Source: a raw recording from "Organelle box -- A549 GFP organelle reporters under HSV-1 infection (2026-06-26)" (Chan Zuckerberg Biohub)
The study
Live A549 human lung adenocarcinoma cells, each well carrying one GFP-tagged organelle marker, are left uninfected or given mCherry-tagged herpes simplex virus 1 (HSV-1) at MOI 3 and imaged on a spinning-disk confocal.

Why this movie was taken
It is one field of many in a systematic collection and was not chosen for what it shows. This field is from infected well B4; the same marker was also filmed in infected well C4 and uninfected well A4. Top left: GFP-tagged ACTB (actin cytoskeleton), a maximum projection that may not span the cells' whole depth. Top right: label-free phase, reconstructed from brightfield, one plane. Bottom left: the virus's mCherry, which fills infected cells, one plane. Bottom right: Hoechst (DNA), one plane. Seven frames, at 0, 3, 6, 9, 12, 15 and 18 h after virus was added; 0.352 µm per pixel. Cells can move, divide or detach unseen between frames. Fluorescence is shown with gamma 0.7 and fixed contrast, and the brightest parts can saturate. Bleaching, drift and focus are not corrected.

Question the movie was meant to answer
Do the actin reporter, cell shape, nuclei and viral mCherry signal change over 18 h after virus is added, and if so, when and in which cells?

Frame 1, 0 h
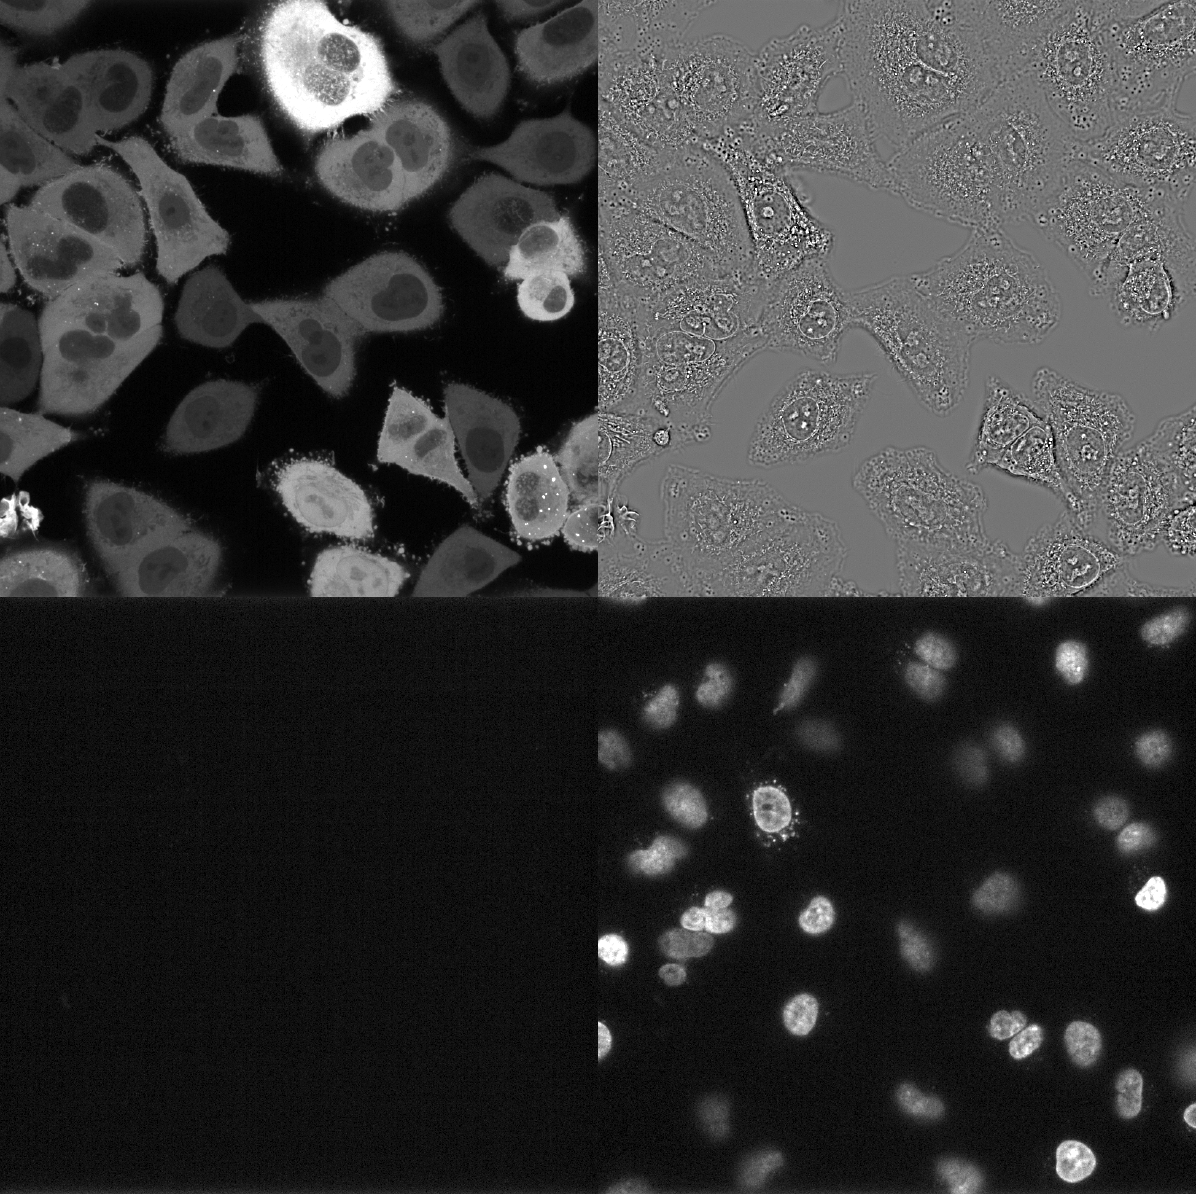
These A549 cells, epithelial cells from a lung tumour, are still in their pre-infection state, a spread and incomplete monolayer with bare gaps between islands. Actin normally cycles between soluble monomers and filaments, which build the cortex, protrusions and adhesions that keep such cells flat. The ACTB-GFP here is mostly a smooth cytoplasmic haze that dims over most nuclei, with fine spikes and dots at some edges and few obvious stress fibres, so it probably reports a large soluble pool as well as filaments. Its level differs greatly between cells, most likely through uneven expression, so each cell is best compared with itself.

HSV-1 is known to enter by membrane fusion, send its capsid along microtubules to the nucleus, and transcribe and replicate its DNA there. mCherry should therefore rise only once viral genes are expressed, and its absence now says nothing about which cells have taken up virus. The experiment asks whether actin, shape and chromatin change with that rise.

Hoechst shows interphase nuclei, several lobed or paired, as is common in tumour lines. One bright, compact pair near the right edge may be freshly divided daughters that have not yet re-spread. One narrow cell has Hoechst-positive specks around its nucleus; similar specks surround some nuclei in uninfected well A4, so they are no sign of infection.

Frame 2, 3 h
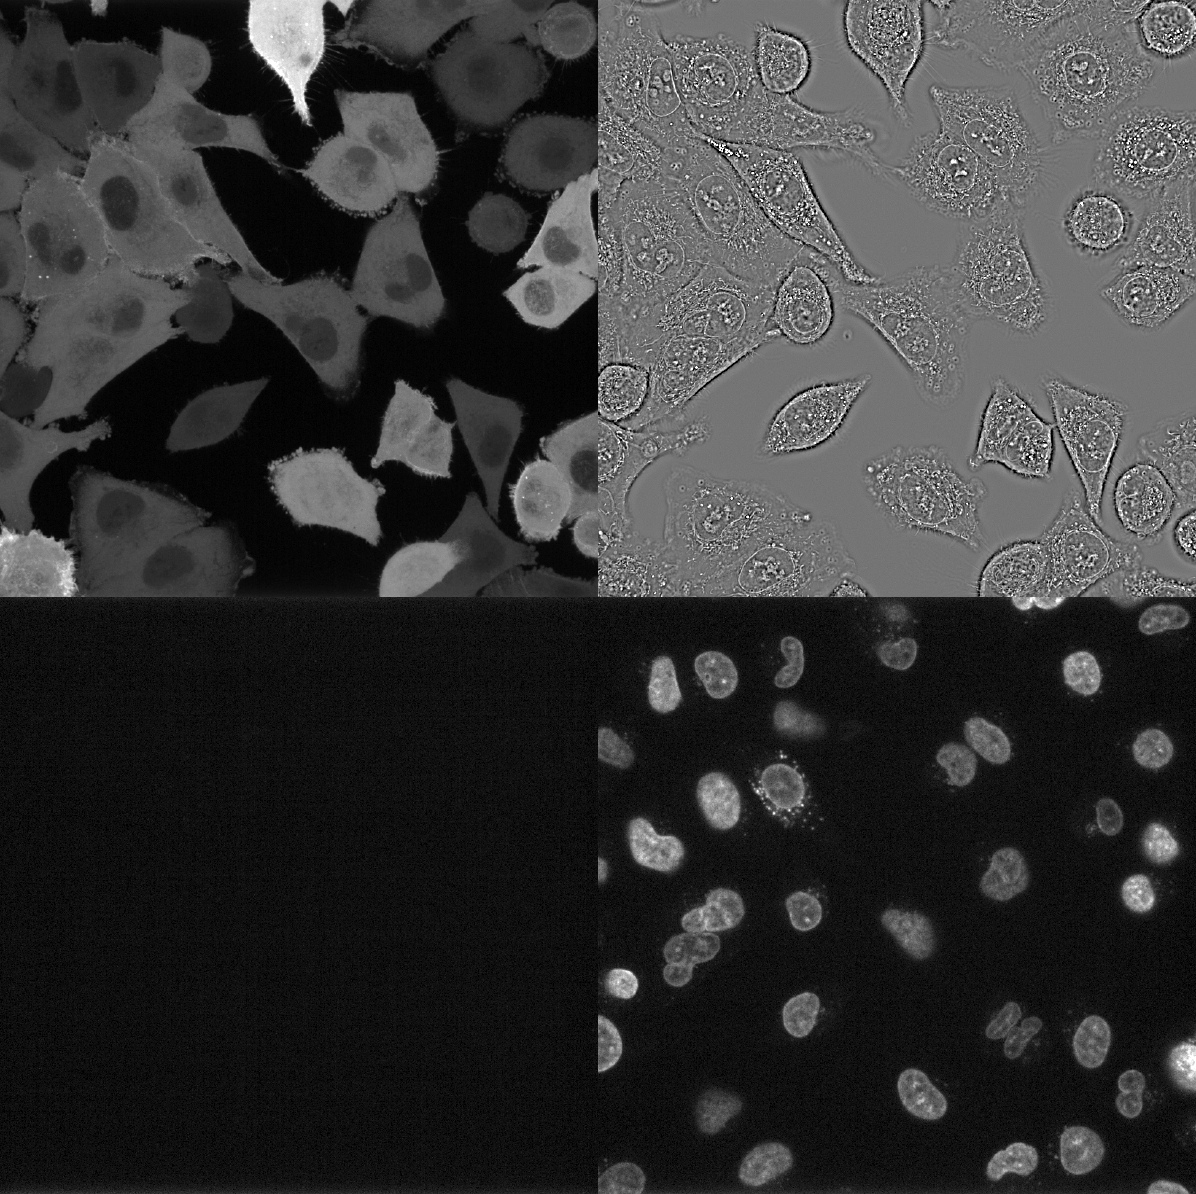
Several cells have pulled in their margins and thickened, while viral mCherry is still undetectable. A flat cell beside the bright pair near the right edge is now round, the small cell at the island's border has contracted into a compact body, and the isolated spindle cell has narrowed from about 23 to 17 µm. Their Hoechst nuclei are not condensed into mitotic figures, so division does not explain the rounding. The contraction is still local: cells cover about 62% of the field, as at 0 h, and the bright, compact pair has flattened.

Fine spikes and small beads at many edges suggest retraction with cortical blebbing. Uninfected cells in well A4 do the opposite over these 3 h: they spread, coverage rising from roughly 40% to 47% in three fields, and the most obvious rounded cells there carry mitotic chromosomes. Interphase rounding is therefore unusual for this line, and an early effect of the virus or its inoculum is likely, although the frames cannot say which, nor whether A4 received a mock inoculum. Early viral activity would fit, since in Vero cells the viral regulator ICP4 already forms nuclear foci at 2 h (PMC6832731).

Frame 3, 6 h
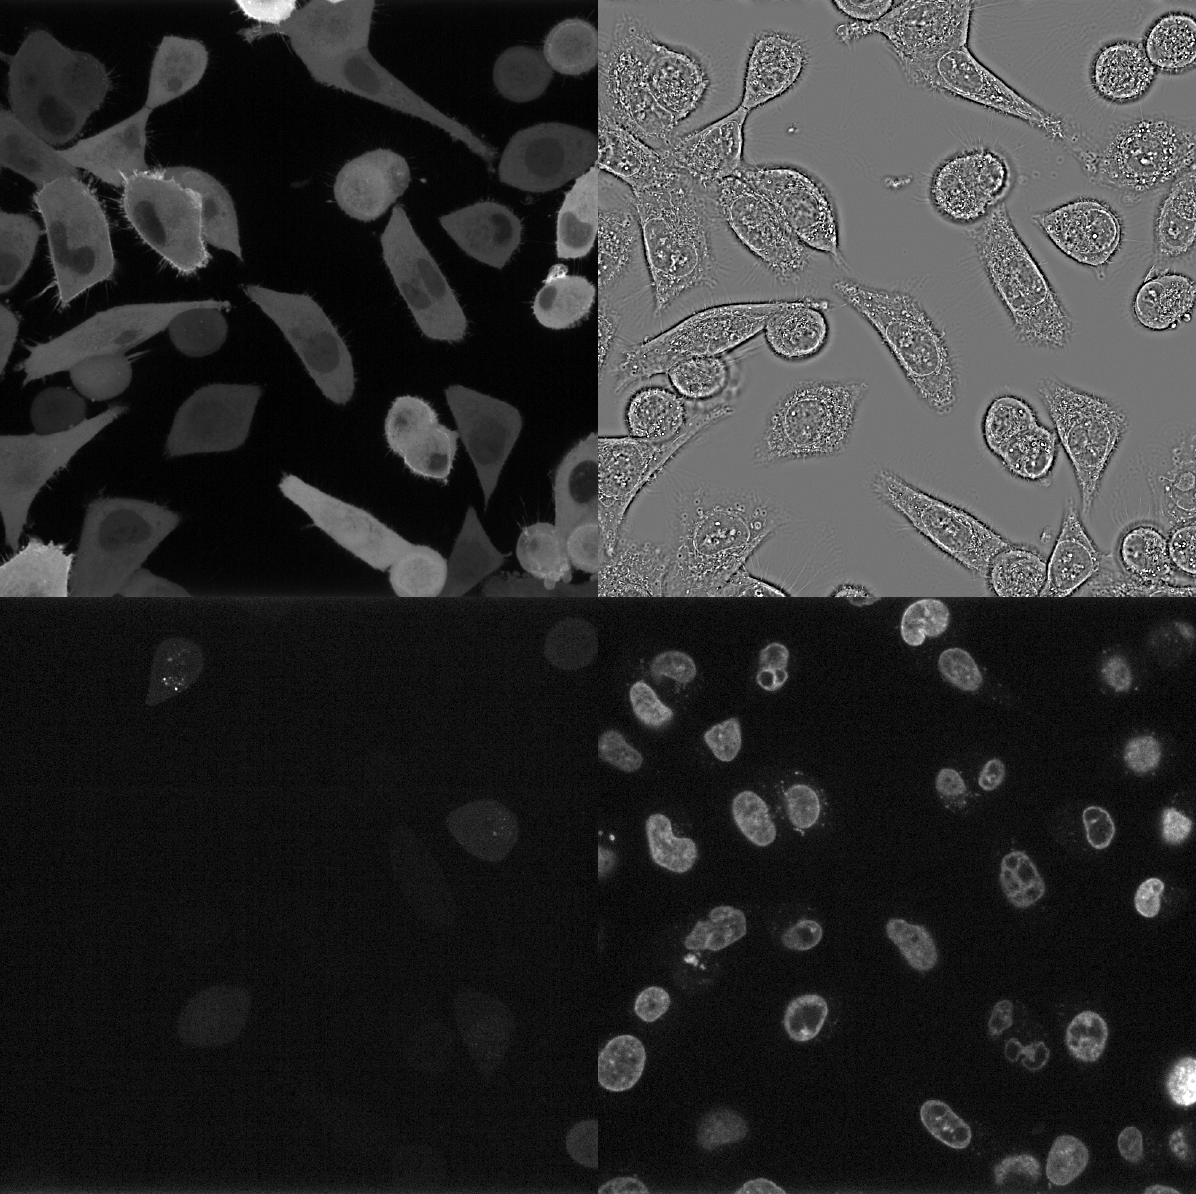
Viral gene expression is now detectable, and some nuclei are being reorganized, while the cell sheet contracts sharply. mCherry appears weakly in a minority of cells: the pear-shaped cell in the upper island, which also has puncta, the isolated spindle cell, the triangular cell, the formerly round cell beside the bright pair, and a few others. In those four, Hoechst has retreated to rims and strands around dark voids. HSV-1 is known to build replication compartments that displace host chromatin, the likely cause here; the voids look too extensive for nucleoli alone. Similar voids in the elongated, strongly ACTB-GFP-expressing cell, whose mCherry is barely above background, suggest the reporter can lag.

The island is breaking up as cells narrow or round and lose contacts. Cells now cover about 43% of the field, down from 63% at 3 h, while uninfected A4 fields have risen to about 60%. ACTB-GFP marks fine straight spikes, probably mostly retraction fibres, and a brighter rim on one contracted cell, consistent with cortical actin.

Rounding does not track mCherry cell by cell: two of the brightest cells are round ones at the field's edge, but several other round cells are dark, while the spindle and formerly round cells have re-spread by roughly a quarter and a third in area. Contraction is therefore a response of the infected culture that precedes the reporter and is reversible in single cells.

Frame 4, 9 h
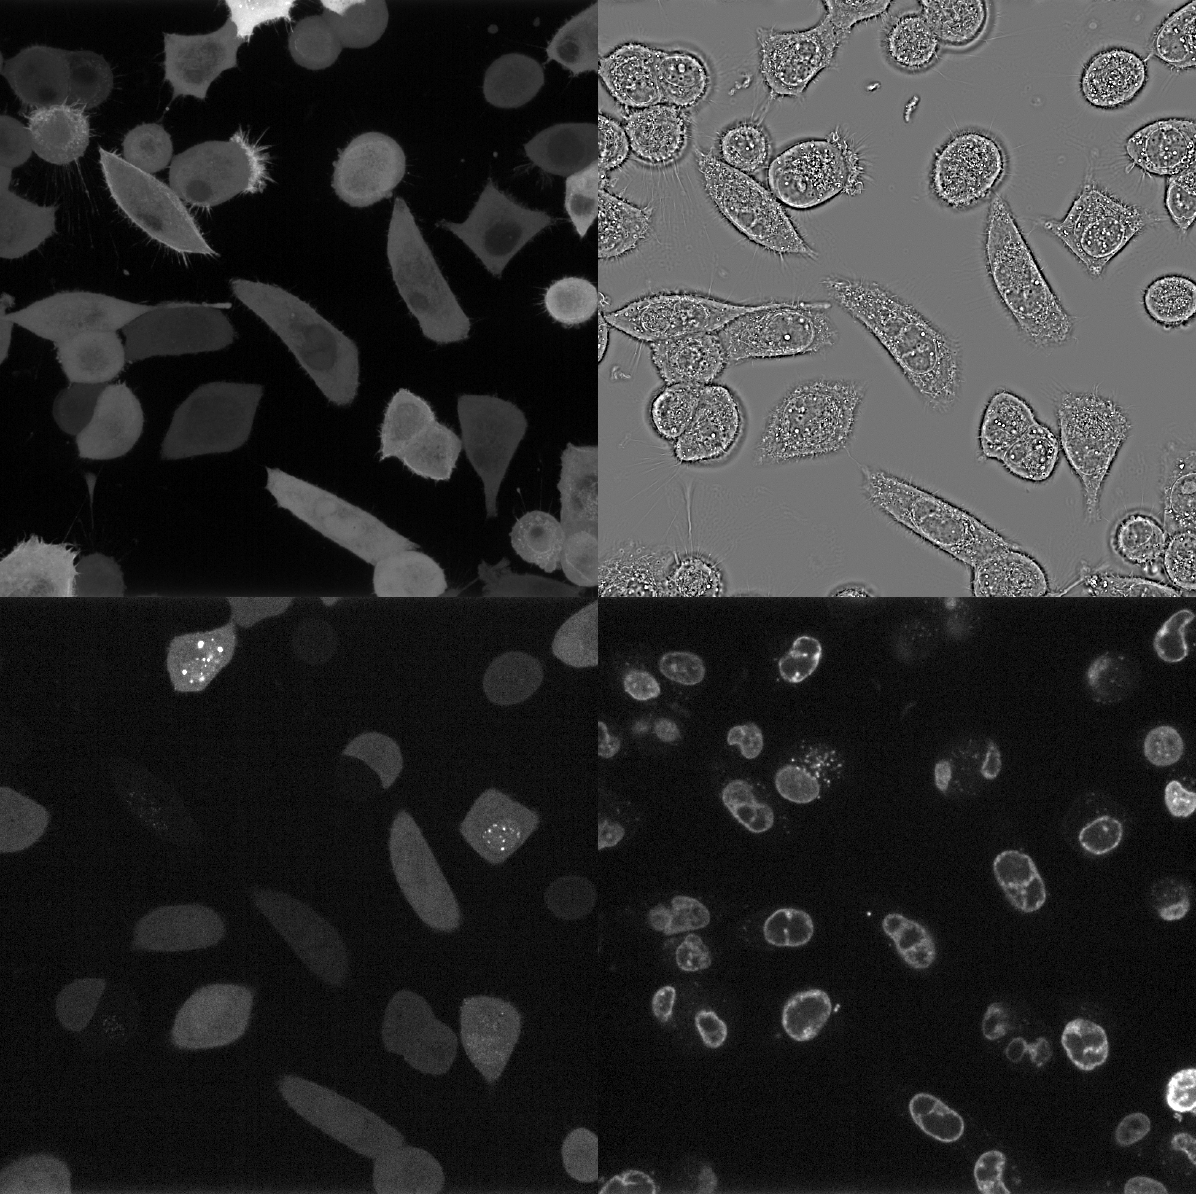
Viral gene expression has spread to most of the isolated cells, and chromatin displacement has advanced with it. mCherry is brighter in the cells that first showed it and now fills others, including the elongated, strongly ACTB-GFP-expressing cell, whose nuclear voids appeared while its mCherry was barely detectable. That supports reporter lag. Hoechst is pushed into thin rims and septa around larger voids, as expected if replication compartments grow and merge, while mCherry-dark nuclei stay more uniform. In the formerly round cell, bright mCherry puncta lie inside the nucleus's Hoechst rim; they may be local accumulations of viral protein, but what carries the tag is unspecified.

In single cells, expression still does not mean rounding. The dim round cell beside the long cell re-spread as mCherry rose, and the formerly round cell drew out pointed corners, reaching about 610 µm² from 360 at 3 h. Meanwhile the upper-left island rounded further, leaving long ACTB-GFP retraction fibres, though several of its cells lack mCherry. The contracted pair's bright cortical rim has faded as it flattened, suggesting relaxed cortical tension. Overall, cells still lose ground, covering about 37% of the field while uninfected A4 cells cover 60% or more, so even these mCherry-dark cells are behaving unlike uninfected ones.

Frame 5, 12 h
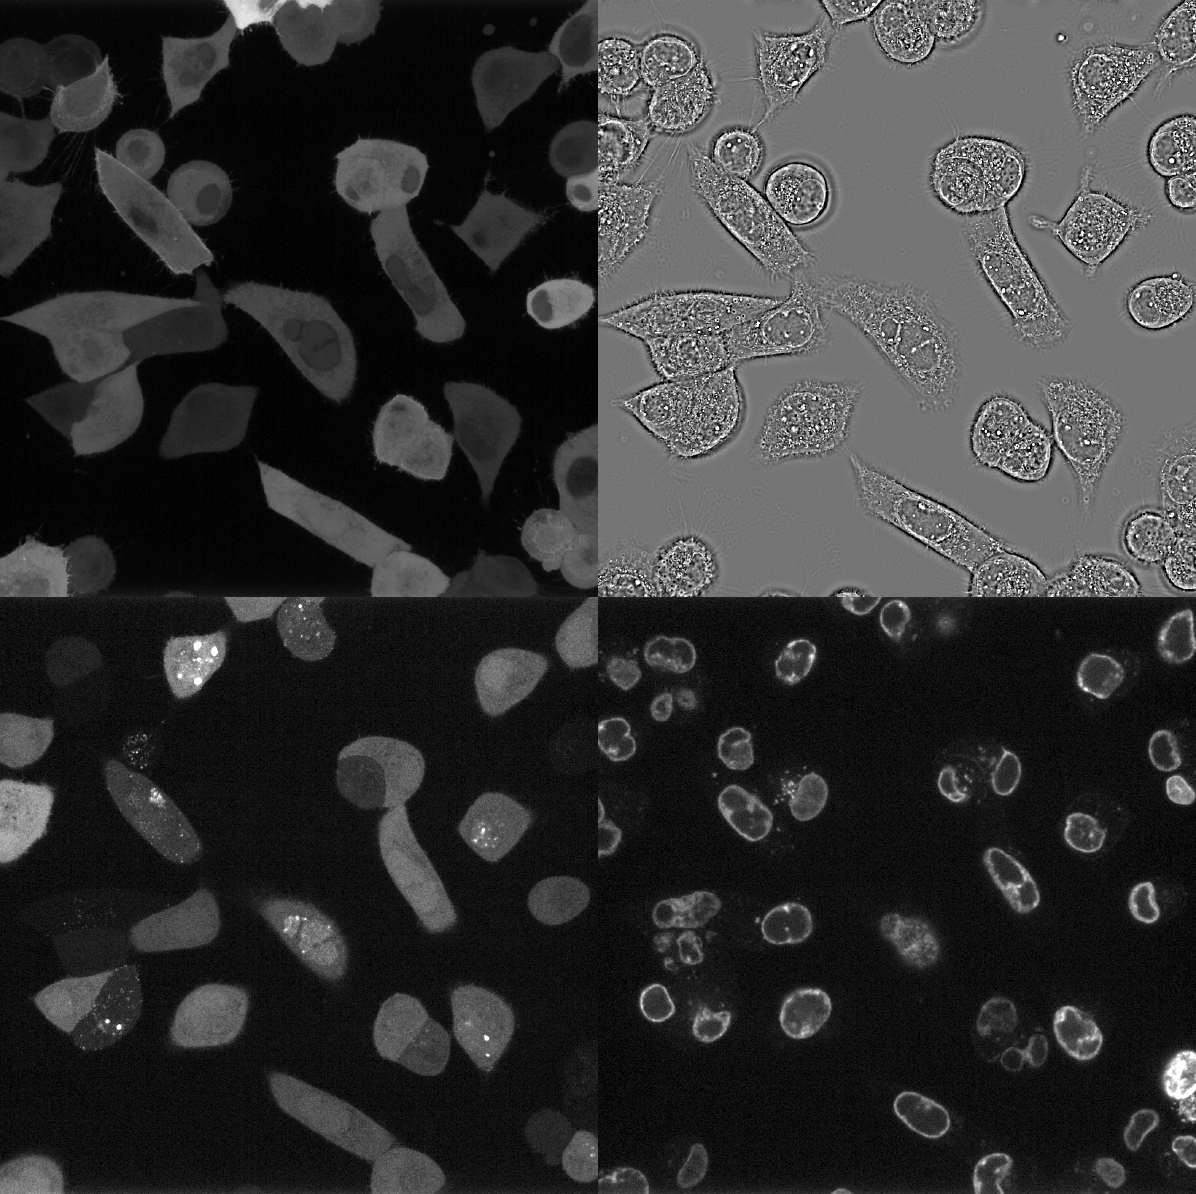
Infection is still advancing asynchronously, with viral expression rising in late cells while earlier ones mature. The narrow cell below the upper-left island and the cell in the lower-left pair, which at 9 h had puncta over a barely detectable haze, now have clear diffuse mCherry. In the tight upper-central pair, the formerly dark partner is now clearly dim-positive, so contact does not synchronize neighbours.

The central elongated cell changed most. mCherry fills lobes over its nucleus, separated by dark septa and dotted with puncta, and phase shows refractile rods along those septa, while its Hoechst rim has given way to a mottled pattern. Coalescing replication compartments are probable, but a different focal plane could soften the rim. Elsewhere chromatin mostly remains at nuclear margins.

Cell shape still does not follow mCherry cell by cell. The central cell broadened, and an infected round cell near the upper right re-spread, its mCherry now brighter over the nucleus than in the cytoplasm. An mCherry-dark cell, probably the one with Hoechst specks at 0 h, lost its spiky ACTB-GFP fan and rounded, its chromatin still fairly uniform. The early contraction has halted, with coverage steady near 38%, and cortical remodelling continues without wholesale actin collapse.

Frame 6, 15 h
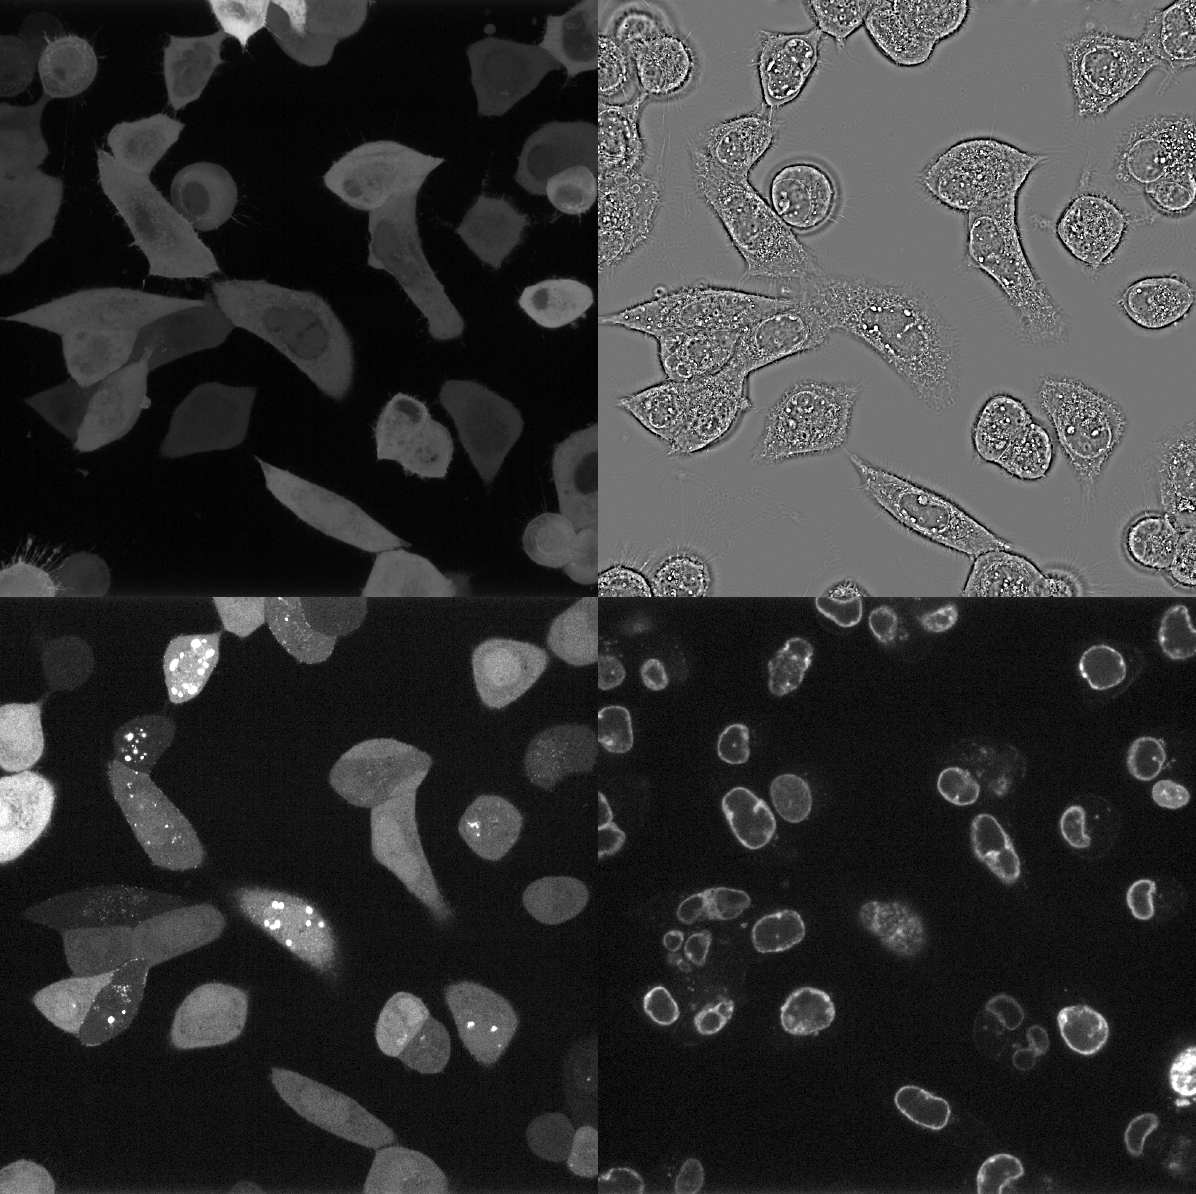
MCherry is now gathering into large bodies in a subset of cells, while others are only starting to express it. In the central elongated cell, about nine bright globules, mostly around the nuclear edge, replace the mCherry lobes. They coincide with refractile bodies in phase, so they are dense structures. The septa have largely gone, with a short remnant still visible in ACTB-GFP, which fits compartments merging; the still-mottled Hoechst probably reflects a plane grazing the nucleus. The pear-shaped cell's globules have grown, while many evenly filled cells have none, so globules do not simply follow expression level. They could be protein aggregates or assembly sites. In the upper-right cell, mCherry remains brighter in the nucleus than the cytoplasm, suggesting nuclear accumulation.

The small round cell that had only faint puncta has flattened while gaining diffuse mCherry and globules, and the upper-central pair has spread as its dimmer partner brightened. The formerly round cell goes the other way, having shrunk from about 610 µm² at 9 h to 430 while strongly mCherry-positive. The round mCherry-dark neighbour keeps fairly uniform chromatin. Elsewhere, the lower-left-corner cell has retracted, leaving ACTB-GFP fibres, so actin remodelling still runs both ways.

